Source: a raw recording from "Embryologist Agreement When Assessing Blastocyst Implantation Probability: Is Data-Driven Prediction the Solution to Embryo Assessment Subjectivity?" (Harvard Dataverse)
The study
Embryologists and a data-driven model graded videos of human IVF embryos for implantation probability, and the work concerns how far such gradings agree. There are no treatment or control groups. This embryo's grades and outcome are not given.

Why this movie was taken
It is one of many recordings collected for grading, not chosen for what it shows, so it may be uneventful. One living embryo sits in a round microwell of a time-lapse incubator (EmbryoScope-type, inferred). Grey is label-free transmitted light at one focal plane, with no fluorescent marker; the large ring is the well wall. There are 462 frames about 15.1 min apart (slightly uneven), from 1.1 h to 116.8 h on the instrument's clock; frame 100 = 26.2 h, 200 = 51.3 h, 300 = 76.3 h, 400 = 101.3 h. Clock zero is inferred to be insemination. Insemination method, culture conditions and pixel size are unknown. The video was compressed, its corner labels blanked, shrunk from 500 to 360 px and given one fixed contrast, without registration. Abrupt whole-field changes in position, focus or brightness are probably from the instrument or dish handling. Structures outside the focal plane may be missed.

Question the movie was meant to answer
How does this embryo change over the recording, and when, as material for judging its implantation probability?

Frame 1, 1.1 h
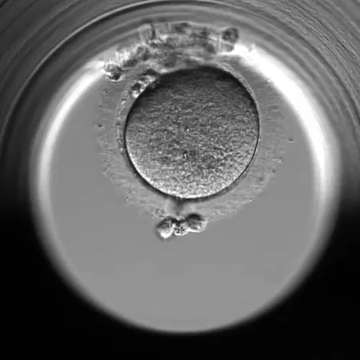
The system is a single human egg, about an hour after presumed insemination, beginning the change from oocyte to embryo. Its large cytoplasm carries the maternal mRNAs, proteins and mitochondria that, from other work, run development until the embryo's own genome takes over at about the four- to eight-cell stage. Around it lies the zona pellucida, a glycoprotein shell that holds the blastomeres together until hatching. Clumps of small cells still cling outside, probably cumulus or corona cells left after stripping; an egg this bare so early suggests ICSI, though the method is not given.

Normally, sperm-triggered calcium oscillations release the egg from metaphase II, a second polar body leaves within a few hours, pronuclei form and fade, and cleavage, compaction and blastocyst formation follow over five days. The recording tests whether, and when, this embryo passes each step.

At present the egg is one round, uncleaved cell with evenly granular cytoplasm and no visible pronuclei, as expected so early. Small refractile bodies sit between egg and zona on one side, probably a fragmented first polar body, which would mean meiosis I is complete. Fertilization itself cannot yet be judged: neither a second polar body nor sperm-derived structures can be identified.

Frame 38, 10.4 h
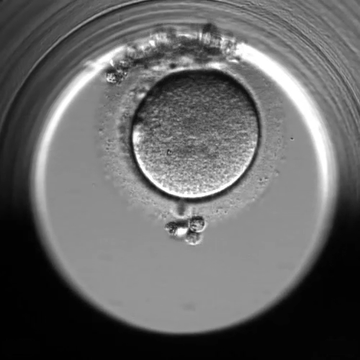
The egg has probably responded to sperm entry, but the movie does not yet show that it has been fertilized. Its outline shrinks by about 5% in diameter, mostly before about 4 h, then holds steady while the space beneath the zona widens on the side of the presumed polar body. Human eggs commonly contract this way after activation, as cortical granules and fluid are released, though a focus shift could exaggerate the shrinkage.

Between 2.9 and 3.1 h a bright and dark spot appears at the egg's edge near those fragments, and it persists. In other human eggs the second polar body leaves about 3.0 ± 1.2 h after sperm injection (PMC10794723), so the time and place suit the end of meiosis II. A shifted first polar body fragment seen out of focus is also possible.

No pronuclei are discernible at 10.4 h, when many zygotes show them. They may be late, absent or outside the focal plane; the small inclusion in the cytoplasm is far too small to be one. The attached somatic cells keep rearranging, so some are probably alive.

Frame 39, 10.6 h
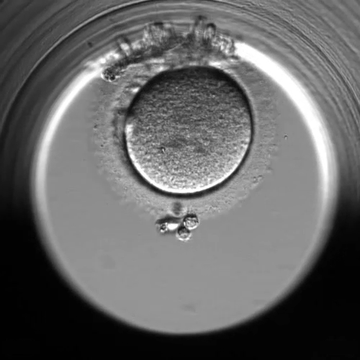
The egg remains a single cell with no clear step toward pronuclear formation or cleavage; in these 15 minutes it mainly changes place. The egg, its inclusion and the zona shift together by about 6% of the egg's diameter, toward the well wall, while the wall itself stays still, so the embryo itself has moved. The egg shows no further shrinkage, so the earlier contraction has not resumed.

The somatic cells between egg and well wall also rearrange, and those on the opposite side turn slightly. Living cumulus cells can adhere and pull, so they might have tugged the egg across, but a small jolt or fluid movement in the dish would explain the shift equally well.

Two faint darker patches deep in the cytoplasm keep roughly the same place relative to the inclusion. They could be organelle-poor regions or out-of-focus pronuclei, but without a sharp envelope or nucleolar precursor bodies, fertilization remains unproven. The spot at the egg's edge also persists, adding no new evidence for a second polar body.

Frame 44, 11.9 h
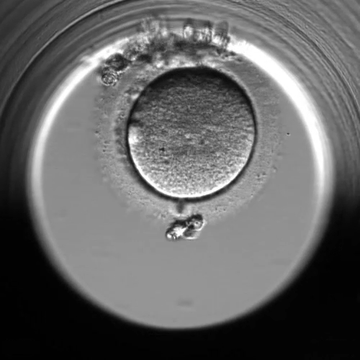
The egg is still one cell that has not clearly formed pronuclei, but material is becoming visible where they would assemble. The two darker deep patches become hard to trace, and by 11.6 to 11.9 h a few lighter, coarser grains lie between their former positions in mid-egg. They could be nucleolar precursor bodies of early pronuclei, or clustered organelles. The inclusion loses its bright centre and the outline of the well wall changes at the same time, so a change of depth probably contributes; movement of organelles by the cytoskeleton cannot be separated from it.

The egg also drifts away from the wall, undoing about half of its jump at 10.6 h and settling by 11.6 h. That fits relaxation after a tug or a jolt.

The clearest change is in the somatic cells. Near the well wall, a stretched strand shortens from about 11.1 h, leaving two rounded, well-outlined cells by 11.6 h, and the opposite cluster draws together. These cells probably released adhesions and retracted their processes; early death or mitotic rounding is also possible.

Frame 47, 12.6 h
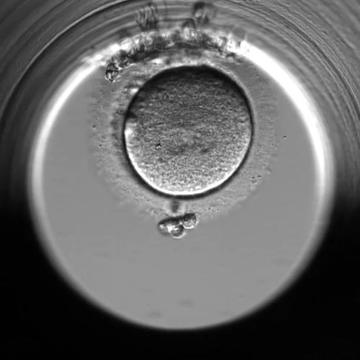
The embryo has rolled slightly rather than passed a developmental step. Between 12.4 and 12.6 h the inclusion, the spot at the egg's edge, the specks in the surrounding coat and the attached cell cluster all turn by about 2 to 3 degrees the same way, while the egg as a whole shifts by about 3% of its diameter toward the well wall, the same direction as the jump at 10.6 h. Egg and coat therefore probably moved as a unit, tugged by adhering somatic cells or nudged by the dish.

In the cytoplasm, two small dark patches are again discernible beside the inclusion, which has regained its bright centre, so the same region has probably come back into focus. They lie just below the light grains of 11.6 to 11.9 h and could be the shaded lower sides of two forming pronuclei. No complete envelope is visible, so fertilization remains undecided.

The somatic cells keep changing: the cluster away from the well wall now shows about three rounded lobes, perhaps from loosened contacts, blebbing or a turned view.

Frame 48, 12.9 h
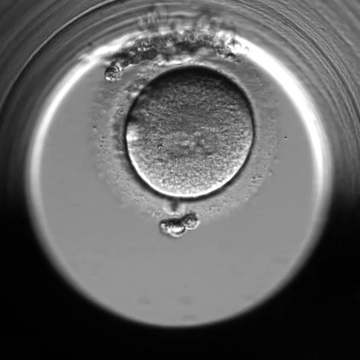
The egg remains one cell, and pronuclei are probably becoming visible in the middle of its cytoplasm. The dark patches near the inclusion give way to a small group of light, coarse grains, with a faint curved edge above those nearer the inclusion. Refractile grains gathered beside a curved boundary are what nucleolar precursor bodies inside a young pronucleus would look like. Clustered organelles remain possible, because no complete envelope is seen and a second boundary is not yet clear, so fertilization is likely but unproven.

The inclusion again loses its bright centre, and specks in the surrounding coat and the wall-side somatic cells change sharpness too, so the egg probably sits at a slightly different depth; that may be what exposes the grains. The egg also moves back by about half of its shift at 12.6 h, while most of the turn remains.

Of the somatic cells, the free cluster now looks like an elongated lobe plus a round one, from cell movement or a changed view.

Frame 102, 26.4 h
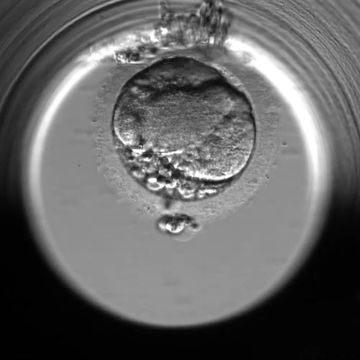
The egg was fertilized, completed its pronuclear stage and has entered first cleavage. Two round pronuclear outlines emerge by 13.4 to 13.9 h and are clear, side by side, from 17.4 to 21.9 h, with nucleolar precursor bodies gathered where they meet; a third pronucleus out of focus cannot be excluded.

The outlines are only ghosts at 22.2 h and gone at 22.4 h while the cytoplasmic inclusion stays sharp, so the envelopes have probably broken down within about half an hour as mitosis began, letting the parental chromosomes join one spindle.

At 25.7 h, about three hours later, the granular cytoplasm pulls away from the egg's edge as a dense core, and by 25.9 to 26.2 h the clearer rim around it is blebbing. By 26.4 h furrows divide the cytoplasm into unequal lobes, and many small, refractile fragments fill the space beneath the zona facing the free somatic cluster. A strongly contracting cortex probably pinched them off. More than two lobes suggests direct or multipolar cleavage, but incomplete furrows or overlapping cells could look the same, so the blastomere count remains uncertain.

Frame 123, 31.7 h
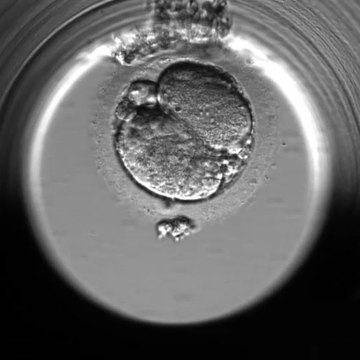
The embryo has resolved a turbulent first cleavage into what looks like two blastomeres of broadly similar size. Lobes and furrows keep changing position from 26.4 to 28.2 h; by 29.2 h one pair of opposing notches dominates, and by 30.0 h a continuous boundary crosses the embryo, then holds. An unstable actomyosin cortex probably made competing furrows before one ring prevailed. My direct or multipolar cleavage reading is therefore weakened, though a hidden third cell or uneven chromosome segregation cannot be excluded. Roughly three hours of reshaping is long, as human cytokinesis usually takes well under an hour.

The fragments facing the free somatic cluster largely vanish from view by 28.2 h, while others collect at both ends of the cleavage plane; some were probably transient blebs that were reabsorbed, others displaced. After 30.0 h the blastomeres press together, crowding the smaller fragments, while one large rounded fragment persists in the opposite notch. No nuclei are clear yet.

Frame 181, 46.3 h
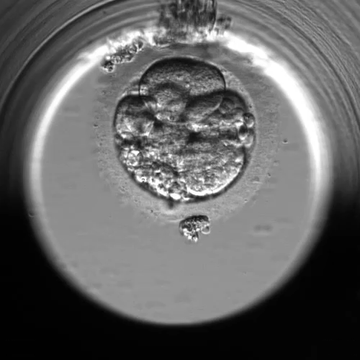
The embryo has passed through its second round of cleavage and now rests as a crowded group of about four or more blastomeres, with substantial fragmentation. The two-cell state lasts through 37.2 h, when one smooth, strongly curved boundary still separates two evenly granular cells, strengthening the two-blastomere reading.

The wall-side blastomere goes first. At 37.5 h its granular cytoplasm draws away from its rim, leaving a clear, blebbing cap, as the whole egg's did at 25.7 h, and by 38.2 h it is lobed. The cell nearer the free somatic cluster stays smooth-edged until 38.2 h, then breaks into lobes and sheds many fragments between 38.5 and 39.2 h. The divisions were therefore probably staggered by about an hour. By 41.5 h a smaller oval cell lies wall-side, with two cell edges overlapping it.

Fragments replace part of the second cell's formerly smooth margin, suggesting its cortex shed cytoplasm during division, as at first cleavage. From 41.5 to 46.3 h the arrangement changes little, consistent with interphase. Overlap prevents an exact count, and no nuclei are clear, so some larger bodies may be anucleate fragments.

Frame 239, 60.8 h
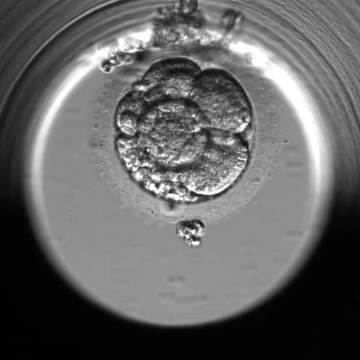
The embryo has begun its third round of cleavage and now shows at least five sizeable cells. From 48.8 to 53.6 h about four large bodies seem to press against one another, and the lens-shaped areas are probably where their outlines overlap in depth, not separate cells. The wall-side blastomere becomes rounder by 53.6 h, as expected from rising cortical tension before mitosis. By 56.1 h it is replaced by a smaller cap and a larger neighbour separated by a cleft, so it probably divided in between, perhaps unequally, though overlap could hide part of the smaller daughter.

The others do not clearly divide with it. From 56.1 to 60.8 h the arrangement mostly settles, with a large central cell and distinct boundaries, so compaction has not begun. Fragments persist facing the free somatic cluster; the small rounded bodies opposite the larger daughters could be fragments or small blastomeres. In other human embryos the major wave of genome activation comes around this stage, but these images cannot show it.

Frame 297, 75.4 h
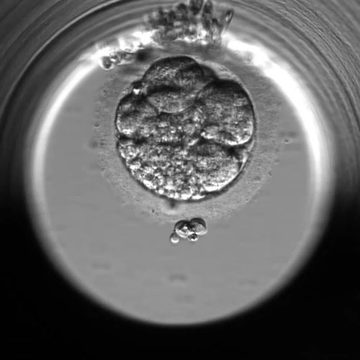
The embryo is continuing its third round of cleavage asynchronously, and fragmentation appears to be taking up more of its cytoplasm. The large blastomere on the side away from the wall is still whole at 65.1 h and by 65.6 h has given way to several small lobes along its cleft. By 68.1 h these have mostly gone and a smaller rounded body remains, so it probably divided with unstable cortical blebbing, as at first cleavage. The central blastomere loses its outline between 65.6 and 68.1 h while neighbouring edges stay sharp, so a focus change alone is unlikely; it probably divided, fragmented or did both.

From 70.6 h change slows. Coarse granular material now fills the centre and extends toward the free somatic cluster, so the count stays uncertain. A small lobe beside the wall-side cap, well outlined from 65.6 to 72.9 h, is only a pale, faint mound by 75.4 h; it has probably shifted in depth rather than been reabsorbed. Clefts between the larger cells remain, so the embryo has not clearly compacted; contacts lost in the granular centre could be early adhesion or simply overlapping fragments.

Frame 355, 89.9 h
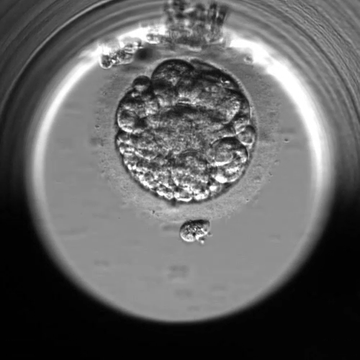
The embryo keeps cleaving and may be starting to compact. The large blastomere away from the free somatic cluster, still whole at 77.9 h, is replaced by 80.2 h by a flattened cell and a rounder one, so it probably divided; a pale round area in the latter could be a nucleus. By 85.2 h the smooth area nearer the cluster has become smaller outlined cells, suggesting another division, though overlap prevents a count.

From 87.4 to 89.9 h the cleft beside the wall-side cap fades, and central boundaries blur into one broad granular area edged by a shallow arc. In other human embryos, E-cadherin contacts and cortical tension pull cells together at about this age. Overlap or a depth change could look similar, and rounded cells or fragments remain outside this mass, so compaction is at best partial. No cavity is visible.

The free somatic cells draw into one granular clump, perhaps adhering or degenerating.

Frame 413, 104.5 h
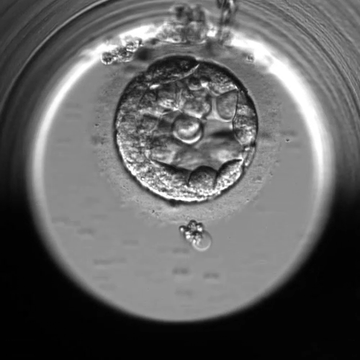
The embryo has compacted and become a cavitating blastocyst. Its cells first merge unevenly: a large wall-side lobe is still set off by a deep cleft at 94.7 h, but by 97.2 h it has joined a broad mass with few visible internal boundaries. Adhesion and cortical tension probably drew the cells together, leaving smaller cells or fragments outside.

Boundaries reappear by 99.7 h, the first angular clear spaces open between cells at 100.2 to 100.7 h on the side away from the granular flank, more join them by 102.0 h, and a large cavity occupies much of the interior by 104.5 h. Other human embryos in time-lapse begin blastulation at about 100 to 102 h (PMC12477988). In other mammalian embryos, outer cells seal with tight junctions and pump sodium inward, so water follows and pools merge into a blastocoel; that probably happens here. The total diameter grows only a few per cent, so the fluid mainly displaces cells outward into a presumptive trophectoderm.

A round cell or fragment overlies the cavity, and cells cluster on its wall side, but an inner cell mass is not yet certain. The free somatic clump becomes beaded with a smooth, pale bleb, favouring degeneration.

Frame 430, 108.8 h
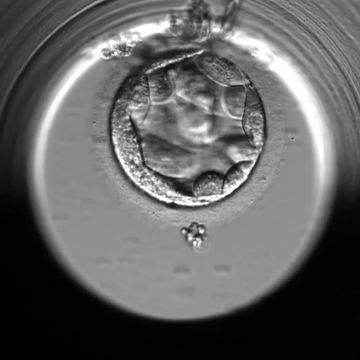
The blastocyst is now expanding as a whole: its diameter grows fairly steadily by roughly 8 to 10%, and the surrounding zona thins. Fluid entry probably continues to outpace leakage, so pressure in the blastocoel stretches both the cells and the zona, although no cell has hatched through it.

Up to 106.5 h, the thick granular flank collapses into a narrow rim, and a lobe bulging into the cavity flattens into a thin, translucent sheet. These cells probably spread into trophectoderm under tension. The cap beside the well wall narrows to a sliver, perhaps excluded material pressed against the zona. Two domed cells facing the free somatic clump flatten little, so stretching is uneven.

The round body over the cavity joins the wall-side cluster by 106.0 h, making it a possible inner cell mass, but the cluster then blurs, probably moving out of the focal plane as the cavity inflates. Bright lines across the cavity may be trophectoderm borders or cytoplasmic strands.

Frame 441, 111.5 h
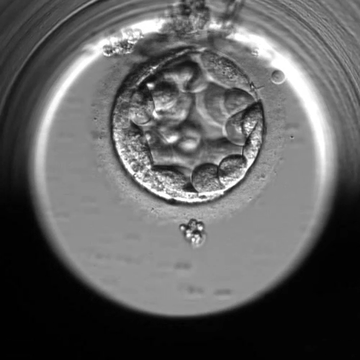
The blastocyst expands a little more, then contracts abruptly. Its diameter grows by about 4% to 110.3 h, then falls by roughly 6% within one 15-minute step, between 110.5 and 110.8 h, and has recovered only about 2% by 111.5 h. So quick a fall suggests blastocoel fluid escaped through a brief break in the trophectoderm seal. It amounts to about a fifth of the volume, near the limit of what has been called a weak contraction in mouse (PMC10546075). With tension released, the rim thickens and the domed cells facing the somatic clump round up.

A thin spike at the embryo's edge, already faint at 109.3 h, points at a smooth round vesicle that appears outside the zona at 110.0 h and enlarges until about 110.8 h. Pressure probably squeezed it through a narrow zona opening, perhaps an injection track; its alignment and growth make drifting debris less likely. A neighbouring rim cell becomes spherical by 110.8 to 111.0 h and shows two outlines from 111.3 h, suggesting mitosis or just recoil and overlap.

Rounded cells gather across the cavity, strengthening the inner cell mass reading, but some may be recoiled trophectoderm.

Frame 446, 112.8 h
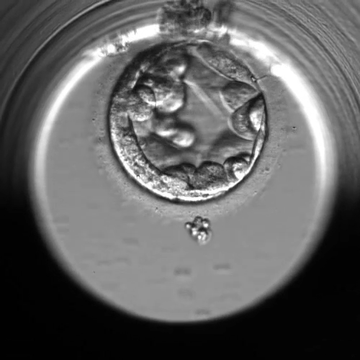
The blastocyst is re-expanding after its contraction: its diameter regains roughly 3 to 4% by 112.8 h, so the trophectoderm has probably resealed and ion-driven water entry again exceeds leakage. The thick granular flank thins and its angular inner edge becomes a smooth curve, as expected when renewed pressure stretches the rim.

The cells facing the somatic clump respond unevenly. Two domes shrink and the outer one becomes smaller lobes by 112.3 h, while their flattened neighbour rounds up by 112.5 h and looks creased by 112.8 h. Rounding against the general stretch could mean mitosis, but blebbing or overlapping cells would look similar. Near the spike, the rim cell that rounded up still shows two parts, a dome toward the cavity and a brightening lens against the zona. They could be daughter cells, but the lens might instead be fluid trapped beneath one cell, so mitosis stays unproven.

A curved line across the cavity straightens by 111.8 h and then persists, perhaps a cytoplasmic strand pulled taut or a trophectoderm border out of focus. Rounded cells remain clustered opposite, still a plausible inner cell mass. The spike lengthens toward the external vesicle, supporting a link through the zona.

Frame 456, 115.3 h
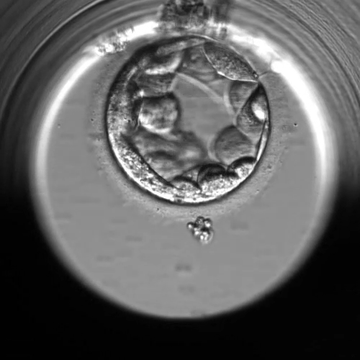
The blastocyst finishes its recovery and then pauses: its diameter grows by about 3% to 113.8 h, slightly past its size before the contraction, then stays level to 115.3 h. The trophectoderm seal has probably held, with fluid entry and leakage near balance for an hour and a half; a dip of about 1% at 114.0 h could be a very small leak.

The presumptive inner cell mass reorganises. Small rounded cells overlap a larger lobe until 113.5 h, then lose their separate outlines by 114.0 h; from 114.5 h the group pulls away from the neighbouring lobe and becomes one compact, rounded mass. Adhesion and cortical tension may be drawing these cells together while the wall stretches, but rolling or overlap could look similar, and its size cannot be judged in one plane.

Facing the somatic clump, the most rounded trophectoderm cell looks creased by 114.0 h, then flattens into overlapping arcs, so division remains possible but no daughters are clear. The flattened cell on the other side of the spike thickens by 115.3 h, from mitotic rounding or local contraction. The line across the cavity bows again, weakening my taut-strand reading. Hatching has not begun.

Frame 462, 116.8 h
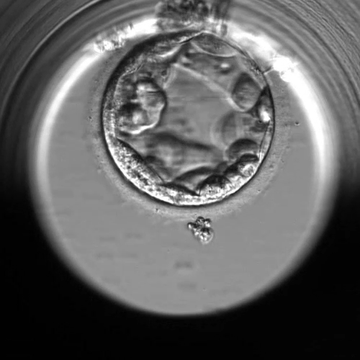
The blastocyst expands again after its pause, and at least one trophectoderm cell has probably divided while under stretch. The thickened cell by the spike is replaced by two lens-shaped cells with a cleft between them at 115.5 h; they then move apart and flatten, the one nearest the spike into a thin rim by 116.8 h. The thickening at 115.3 h was therefore probably mitotic rounding.

The diameter grows by another 4 to 5%, to about 6% above its peak before the contraction, so the seal has held through this division.

The presumptive inner cell mass does not stay compact: it becomes angular at 116.0 h, broadens along the wall into a notched crescent by 116.3 h, and is lobed by 116.8 h. Its cells may be spreading, dividing or being pulled by the stretching wall, but rolling could also expose other lobes. Its small apparent size remains uncertain in one plane.

The recording ends with an expanded, unhatched blastocyst.

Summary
A human egg starts development on maternal stores. Cleavage divides its cytoplasm, adhesion compacts the cells, and an epithelium that probably pumps ions inflates the blastocyst (mechanisms known from other work). Here the egg contracted slightly before about 4 h, and a spot that may be the second polar body appeared at about 3 h. Two pronuclei were outlined from about 13.4 to 13.9 h, clear from 17.4 to 21.9 h and gone by 22.4 h. First cleavage was turbulent: cytoplasm drew away from a blebbing rim from 25.7 h, furrows shifted from 26.4 to 28.2 h, fragments appeared, and about two blastomeres had settled by 30.0 h. The wall-side blastomere began dividing at 37.5 h and the other about an hour later, giving about four or more cells by 41.5 h and at least five sizeable cells by 60.8 h. Contacts blurred from 87.4 h, a broad mass formed by 97.2 h, the first clear spaces opened at 100.2 to 100.7 h, and a large cavity was present by 104.5 h. The blastocyst expanded while its zona thinned, contracted by about 6% in diameter within 15 minutes (110.5 to 110.8 h), re-expanded past its earlier size by 113.8 h, paused, then expanded again. It ended at 116.8 h expanded and unhatched, with a thin, uneven trophectoderm and a lobed presumptive inner cell mass.

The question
The movie answers the developmental question partly. It clearly shows two pronuclei (17.4 to 21.9 h), their loss (22.4 h), the start of cleavage (25.7 h), a fragmented multicellular embryo (60.8 h), cavitation (100.2 to 104.5 h) and expansion (108.8 and 116.8 h). Exact cell counts, later division times and the start of compaction stay uncertain because cells overlap in one plane. For grading, expansion and quick recovery are favourable; irregular first cleavage, fragmentation, uneven trophectoderm and an apparently small inner cell mass are less so. Spontaneous collapse has been linked to lower euploidy and pregnancy rates (PMC10546075), but definitions vary and this contraction was small, so its weight here is unclear. Chromosome content and uterine receptivity are invisible and the outcome is not given, so the movie supplies material for judging implantation but cannot establish its probability.

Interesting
First, competing furrows and heavy fragmentation at 26.4 to 28.2 h did not prevent blastulation. At the first division and again in a two-cell-stage blastomere at 37.5 h, granular cytoplasm withdrew from a blebbing rim just before furrows formed. Unstable cortical actomyosin or an abnormal spindle could be responsible, and aneuploid cells or fragments may have been excluded later. The reshaping is well supported; its cause is not. Live spindle and actin imaging in donated research embryos, with separate sequencing of excluded material, would test this.

Second, a vesicle outside the zona at 110.0 h, aligned with a spike at the embryo's edge, enlarged and was followed by an abrupt contraction within an hour. Cytoplasm may have been squeezed through a narrow zona opening, possibly an injection track, but a link to the contraction is speculative. Focal stacks, a membrane dye and injection-site records would help.

Third, a rim cell thickened at 115.3 h, became two cells by 115.5 h and flattened by 116.8 h while expansion continued, so the trophectoderm probably divided without losing its seal. Confidence is moderate; chromatin and tight-junction reporters with a fluid-leak tracer could test it.

